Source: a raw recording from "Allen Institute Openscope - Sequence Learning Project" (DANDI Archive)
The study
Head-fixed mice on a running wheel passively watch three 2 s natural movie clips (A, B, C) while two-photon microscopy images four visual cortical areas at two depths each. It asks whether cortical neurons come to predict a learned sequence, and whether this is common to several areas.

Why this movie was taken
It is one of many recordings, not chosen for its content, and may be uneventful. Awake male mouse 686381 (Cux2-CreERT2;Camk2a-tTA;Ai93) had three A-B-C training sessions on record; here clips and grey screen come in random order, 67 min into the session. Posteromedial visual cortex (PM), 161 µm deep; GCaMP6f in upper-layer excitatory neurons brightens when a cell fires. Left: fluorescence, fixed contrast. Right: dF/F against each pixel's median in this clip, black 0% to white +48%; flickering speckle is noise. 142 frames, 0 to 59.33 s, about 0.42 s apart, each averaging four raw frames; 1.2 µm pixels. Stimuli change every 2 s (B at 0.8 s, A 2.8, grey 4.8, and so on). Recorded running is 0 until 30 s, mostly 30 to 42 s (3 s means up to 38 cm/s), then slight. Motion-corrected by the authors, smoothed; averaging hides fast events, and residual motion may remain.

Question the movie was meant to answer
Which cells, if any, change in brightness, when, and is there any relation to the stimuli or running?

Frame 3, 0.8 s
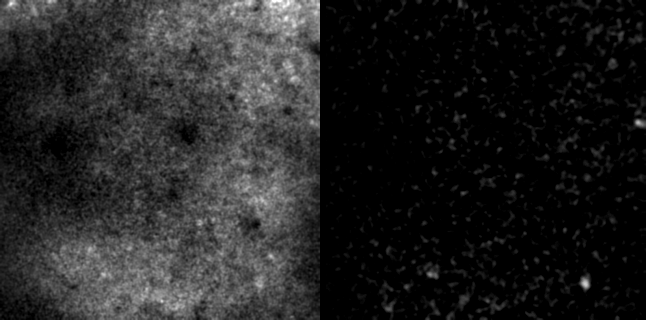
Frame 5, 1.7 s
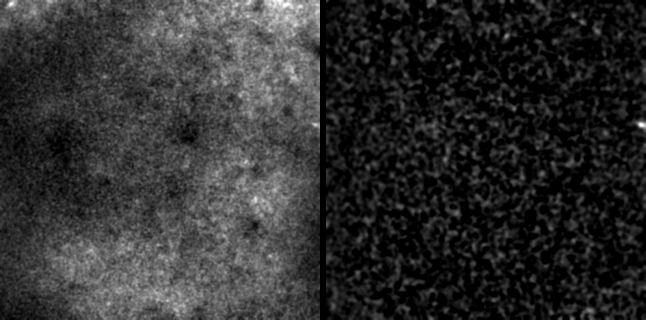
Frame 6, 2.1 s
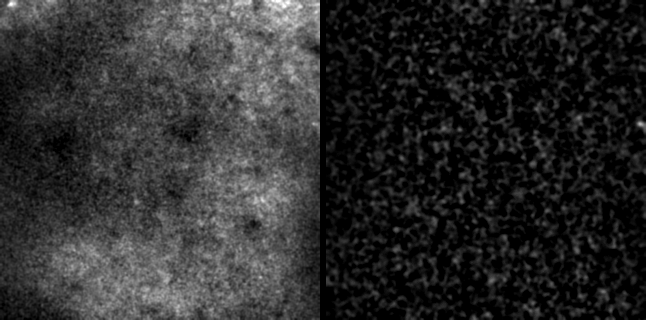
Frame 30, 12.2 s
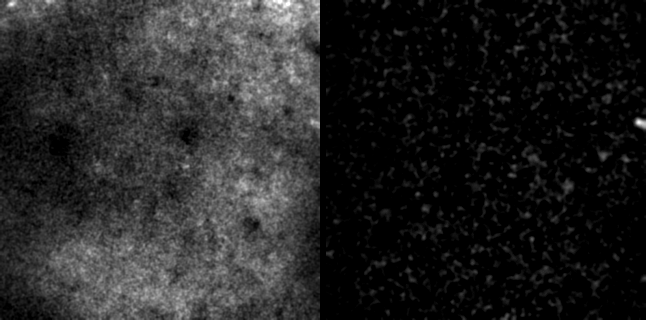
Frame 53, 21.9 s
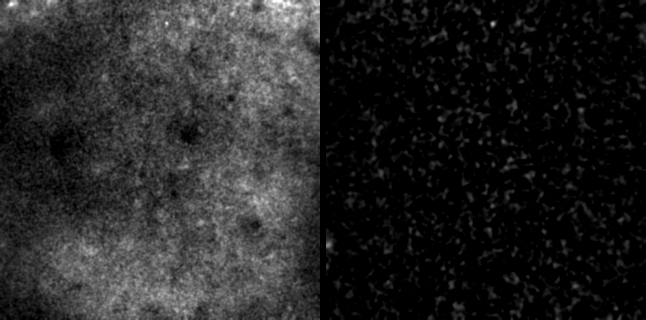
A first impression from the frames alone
A neuron fires at the end of every clip C, whatever comes next. Seen: the same soma brightens at the C-to-B (0.8 s), C-to-grey (16.8, 42.9, 48.8 s) and C-to-A (38.7 s) changes. By the notes it does so at all nine C endings and at none of the other 21 changes, at rest and while running. Inference: it follows C's last images or the loss of C and does not code the next stimulus. C is the last item of the trained A-B-C sequence, so an end-of-sequence signal is a third, untested possibility. Strength varies widely, so timing is reliable while gain is not.

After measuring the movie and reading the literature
A cell fires as movie clip C ends
One visual-cortex neuron in a passively watching mouse was brighter at all nine endings of the same movie clip (clearly so at seven) than at any of 21 other changes, but its neighbours prefer other moments of the clips, so it most likely responds to the clip's last images.

The needed test, whether C's images or C's disappearance drives this cell, cannot be settled here: the clip's images and unaveraged frames were not available. Nor was this cell seen before training.

The first reader's cell is real. It is one soma in one movie of posteromedial visual cortex, in a mouse watching clips in random order. All nine C endings gave a larger response than any of the other 21 stimulus changes (exact p = 7e-8). Seven are clear alone; two (12.8 and 56.9 s) are within noise and count only by rank. Motion was at most 0.2 px, there were no duplicated frames, and label shuffling never produced such a cell. Display scaling cannot create clip-specific timing, but four-frame averaging hides the onset. Gain varied about ninefold, with no evident link to the next stimulus. "Whatever comes next" covers grey (5), B (3) and A (1), never C in this movie, and running covers essentially one ending.

The simplest meaning is that the neuron prefers the last moment of C. Ten cells in this field passed the same strict screen at different moments of B and C, including one at the end of B and a second, fainter spot at the end of C. The fitted fluorescence onset falls at the recorded end of C, stable to dropped trials and jittered event times. PM-region neurons lag movie frames by about 91 ms, and start-locked cells in this movie mostly begin 0.1 s or more after a clip starts. An offset response should therefore come later than this one. I infer that the last ~0.1 s of images drive it, at about 70%.

Some measurements went the other way. C-end cells in three of five other movies are less exclusive than this one. The two in a mouse with no training on record have later fitted onsets, up to 0.25 s, which suit an offset or change response. They show that a C-boundary cell can exist without recorded training, not that this cell is untrained or of the same type. Event times are rounded and plane timing is unknown, so an offset response specific to C stays possible at about one in four. A learned end-of-sequence signal is unlikely but untested for this cell.

No paper on this dataset was found. The nearest, PMC10619982, reports that 97% of AM-PM units prefer particular movie segments, some with fields of 66 ms or less; PMC8397750 reports precise timing with unstable gain in V1, across weeks. What is left as new is one clean example at a clip's end, among several following stimuli.

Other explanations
1. Response to C's disappearance or the change away from it (offset/transition), about 23%. FOR: locked to the boundary whatever follows; cells elsewhere with later onsets. AGAINST: fitted onset of this cell is too early for offset plus latency; nothing at A, B or grey endings, so it must still depend on C's final image. Not excluded.
2. Learned end-of-sequence signal, about 5%. FOR: C ends the trained A-B-C. AGAINST: C-end cells in a mouse with no training on record (2 cells, less exclusive); B-end cells. This cell before training was not seen, so it is untested for this cell.
3. Artefact, about 2%. Motion and chance excluded. Crosstalk from another depth was not testable; it would change which cell it is, not the timing.
4. Running: the largest event is near running, the second largest is at speed 0 (16.8 s), so running is not required; an effect on gain is untested.

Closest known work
Nearest: PMC10619982 (opened, passages read; Purandare and Mehta 2023). Neuropixels, passive mice: 97% of AM-PM units selective for movie segments, fields of 66 ms or less shown for AM-PM, AM-PM latency 91 ms. Same: brief firing at a fixed movie time in this region. Differs: spikes, one long movie, no random order of clips and grey. Left as new: only an example at a clip's end, shown with several different following stimuli.
PMC8397750 (opened, passages; Xia et al. 2021): V1 L2/3 calcium imaging; episodes precise in time with gain unstable across weeks. Differs: V1, weeks rather than one minute.
PMC10849505 (opened, passages): trained ABCD sequences in V1 L2/3, 'time fields', omission activity; the passages read contained no sequence-end cell.
PMC8655498 (opened, passages): V1 responses to sudden stops of visual flow, explained by sensory and motor tuning rather than prediction error.

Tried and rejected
Motion, splicing and saturation as causes; chance selection.
A phase-binned scan missed this cell (p = .098, labelled grey onset) because its events straddle the clip boundary; boundary-centred windows recover it. In that scan 18% of 108 ROIs had p<.02.
Pre-end rise averaged over trials: inconclusive; replaced by the sub-frame fit.
Amplitude by next stimulus: no visible difference, too few trials.
C followed by C in other movies: clear in rec_16015038 (z 11.9, 8.9), rec_16015780 (5.1, 5.3) and one rec_16015616 cell (6.5, 3.8); weak for the other rec_16015616 cell (4.8, 2.7, and 2.0 at the next C ending).
Searches for offset or end-of-sequence cells found nothing closer; that is not proof of absence.

